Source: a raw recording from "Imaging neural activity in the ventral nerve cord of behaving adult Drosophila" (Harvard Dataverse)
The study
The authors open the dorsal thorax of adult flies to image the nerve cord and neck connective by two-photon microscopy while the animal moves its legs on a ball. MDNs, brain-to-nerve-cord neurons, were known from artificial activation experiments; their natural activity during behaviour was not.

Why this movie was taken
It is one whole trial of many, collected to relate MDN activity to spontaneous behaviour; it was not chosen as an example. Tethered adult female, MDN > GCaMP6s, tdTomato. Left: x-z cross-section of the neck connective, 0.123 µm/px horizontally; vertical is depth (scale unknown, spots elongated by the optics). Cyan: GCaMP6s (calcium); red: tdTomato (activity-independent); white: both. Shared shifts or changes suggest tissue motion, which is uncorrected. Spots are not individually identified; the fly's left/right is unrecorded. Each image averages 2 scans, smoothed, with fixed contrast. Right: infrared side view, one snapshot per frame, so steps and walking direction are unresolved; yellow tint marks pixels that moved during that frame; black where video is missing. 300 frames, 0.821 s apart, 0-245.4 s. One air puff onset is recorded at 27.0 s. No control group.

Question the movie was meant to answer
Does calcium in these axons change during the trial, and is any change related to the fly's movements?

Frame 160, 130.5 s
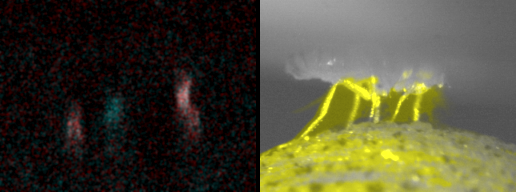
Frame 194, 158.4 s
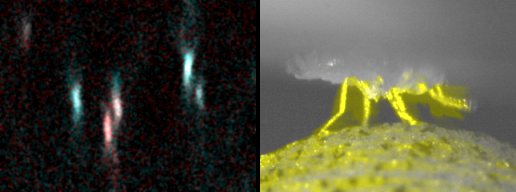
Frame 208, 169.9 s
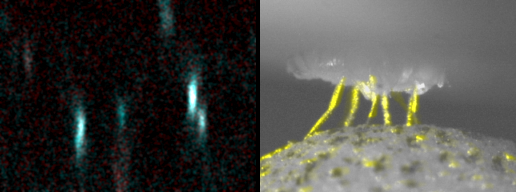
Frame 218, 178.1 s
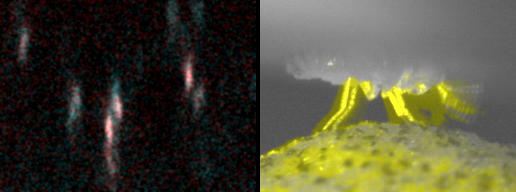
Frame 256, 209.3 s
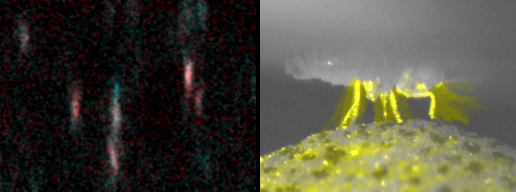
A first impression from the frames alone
The two high-calcium standstills share a held, spread-leg pose unlike the low-calcium rest. Seen: at 146.9 and 216.7 s the fly is motionless with GCaMP6s dominating the outer axons, and the limbs are held almost alike, with a rear leg extended far back on a raised joint and the legs spread. In the early rest (6.6-20.5 s) the rear legs stand steeply and close together, and the axons are tdTomato-rich. The notes treat all standing as one state. Inference: MDN activity may mark a held stance inside a motor programme, such as an arrested stride or a pause before reversal, rather than settled rest. This could help explain why stillness alone does not predict calcium. Alternatives are coincidence between only two events, or leg-sensor feedback from the pose driving the axons.

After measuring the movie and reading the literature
Backward-walking neurons stay active in some still poses
In five of five longer, still stops by two flies with hind legs reaching back and feet planted, neurons known for driving backward walking kept a high calcium signal, while in ten of ten of their other long stops, nearly all with front legs rubbing or held up, it was not high at the end; a third fly did not clearly show this and the cause is untested.

Moonwalker Descending Neurons (MDNs) make flies walk backward when activated. The reader noticed that two later standstills had bright calcium and a spread pose with a hind leg back, unlike the dim early rest.

What could not be tested comes first: nothing was silenced, and walking direction is unresolved in snapshots 0.8 s apart. Cause and 'arrested reversal' are therefore untested. Pose over all 43 stops, single-frame ones included, was not significant, and fly 2 shows no clear relation.

The observation holds. The calcium/reference ratio was about 0.6 in the early rest and 1.3-2.1 in the two stands, with little matching change in the red reference; a fixed box gives the same. Leg masks overlap 0.50 between the stands and hardly at all with the rest. Calcium rose slightly over 8-9 s of standing, but fell by more than half in about 4 s of the early rest. I infer continued firing during immobility. Averaging two scans, smoothing and fixed contrast cannot create a plateau in one channel; clipping would hide, not create, the rise. Residual tissue motion may alter single values. Whole trials were used, not excerpts, but only four of the deposited trials.

Among 19 stands of at least four frames, 6 of 8 spread ones and 0 of 11 gathered ones ended in their movie's top calcium quarter. In flies 1 and 3 this is 5 of 5 against 0 of 10; in fly 2, 1 of 3 against 0 of 1. Criteria were set after seeing data and scoring was partly blind. A measured hind-leg extent agrees in fly 3 (rho 0.70), although the change in calcium during a stand barely follows it.

Much speaks against pose as the driver. Calcium rose before both fly 1 stops and peaked during later movement. Frame 127 was spread but dim, frame 60 gathered but bright. On rechecking, all nine dim long stands of fly 3 involve grooming, moving or raised forelegs, so hind-leg pose and foreleg behaviour are confounded there; yet some grooming stops, mostly in fly 2, were bright.

My reading is that stillness is not one state: MDN activity persists in some planted halts and falls in grooming or settled stops. Which feature matters remains open.

The nearest paper, the source, ties MDN transients to brief backward walking. Sustained activity is discussed for backward bouts, and brake neurons can hold legs despite imposed MDN activation. What appears new, after seven searches, is natural MDN activity sustained during standing and differing between kinds of stand. Archived ball velocity and full-rate video could test it.

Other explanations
1. Foreleg grooming or raised forelegs go with MDN silence and hind-leg pose is incidental (about 40%; a narrower reading of the same contrast). For: on rechecking, all 9 low long stands in fly 3 contain moving, grooming or raised forelegs, including four I had scored 'forelegs down'; fly 2 1454 frames 14-18, hind leg back but grooming, fell to 0.52 of start. Against: fly 1's early rest is low without visible foreleg rubbing (one stand; mouth-part movement near the forelegs is visible); fly 2 1454 frames 132-134 groom at 1.15-1.36, fly 2 1503 frames 34-38 at 0.92-1.28, fly 3 frame 210 at 1.52. Pose and grooming cannot be separated in fly 3.
2. First reader's held stance within a motor programme, with hind-leg pose as the key (about 25%). For: fly 3 rho 0.70. Against: frames 60 and 127; fly 2; confound with grooming.
3. Leg-sensor feedback drives the axons (about 7%). Against: calcium precedes both fly 1 stops.
4. Coincidence or carry-over from the preceding bout (about 20%). For: few stands, two flies; rearward legs vs before-to-end calcium change rho only -0.04 to 0.26 in fly 3. Against: plateaus and rises during 7-9 s stands; circular-shift tests.
5. Imaging artefact (under 3%).
6. Labelled cells other than MDN; the line shares VT50660-AD with the ascending MAN line, and MAN cells fire when flies push down with six legs. Not testable here.

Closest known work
Nearest: PMC6197219 (opened), the same recordings: MDN active with backward walking; dMAN active when six legs push down. Left as new: MDN calcium sustained while the fly stands, differing between kinds of stand.
PMC7710706 (opened): MDN acts most on hind legs; tonic MDN activity and sustained calcium during backward bouts. Differs: walking, not standing.
PMC9605690 (opened in part): a few descending neurons encode resting. Differs: not identified there as MDN.
PMC11446846 (opened in part): brake neurons lock legs in stance despite imposed MDN activation, and stabilise standing legs in grooming. Differs: no natural MDN recording in passages read.
PMC13001486 (opened in part): MDN-activated flies with Inx8 knockdown pause. Differs: perturbed flies.

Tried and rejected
Leg-reach measure 1 saturated in fly 2; measure 2 had a wrong threshold and returned empty masks, so its null is void; measure 3 outlines legs and separates known main-movie cases (52 vs 544, 575 px). With measure 3, fly 2 gave no relation (quiet frames rho 0.27, p=0.30 and -0.20, p=0.41), and fly 1 over all 7 stops gave rho -0.18. Fly 3: 0.54-0.69 over cut-offs (circular p 0.046 to 0 of 280 shifts); end-of-stand value weaker (0.35-0.62, p 0.118 to 0.007). Pose scores were shuffled and calcium-hidden, but I had seen some fly 1 and fly 3 frames with calcium. The foreleg score used one mid-stand frame and was wrong for several fly 3 stands, so only hind-leg classes are relied on there. The 4-frame limit and top-quarter criterion were chosen after the fact. My first draft called fly 3 frames 228-231 planted; they are grooming. Not run: silencing, full-rate joint tracking, ball velocity.

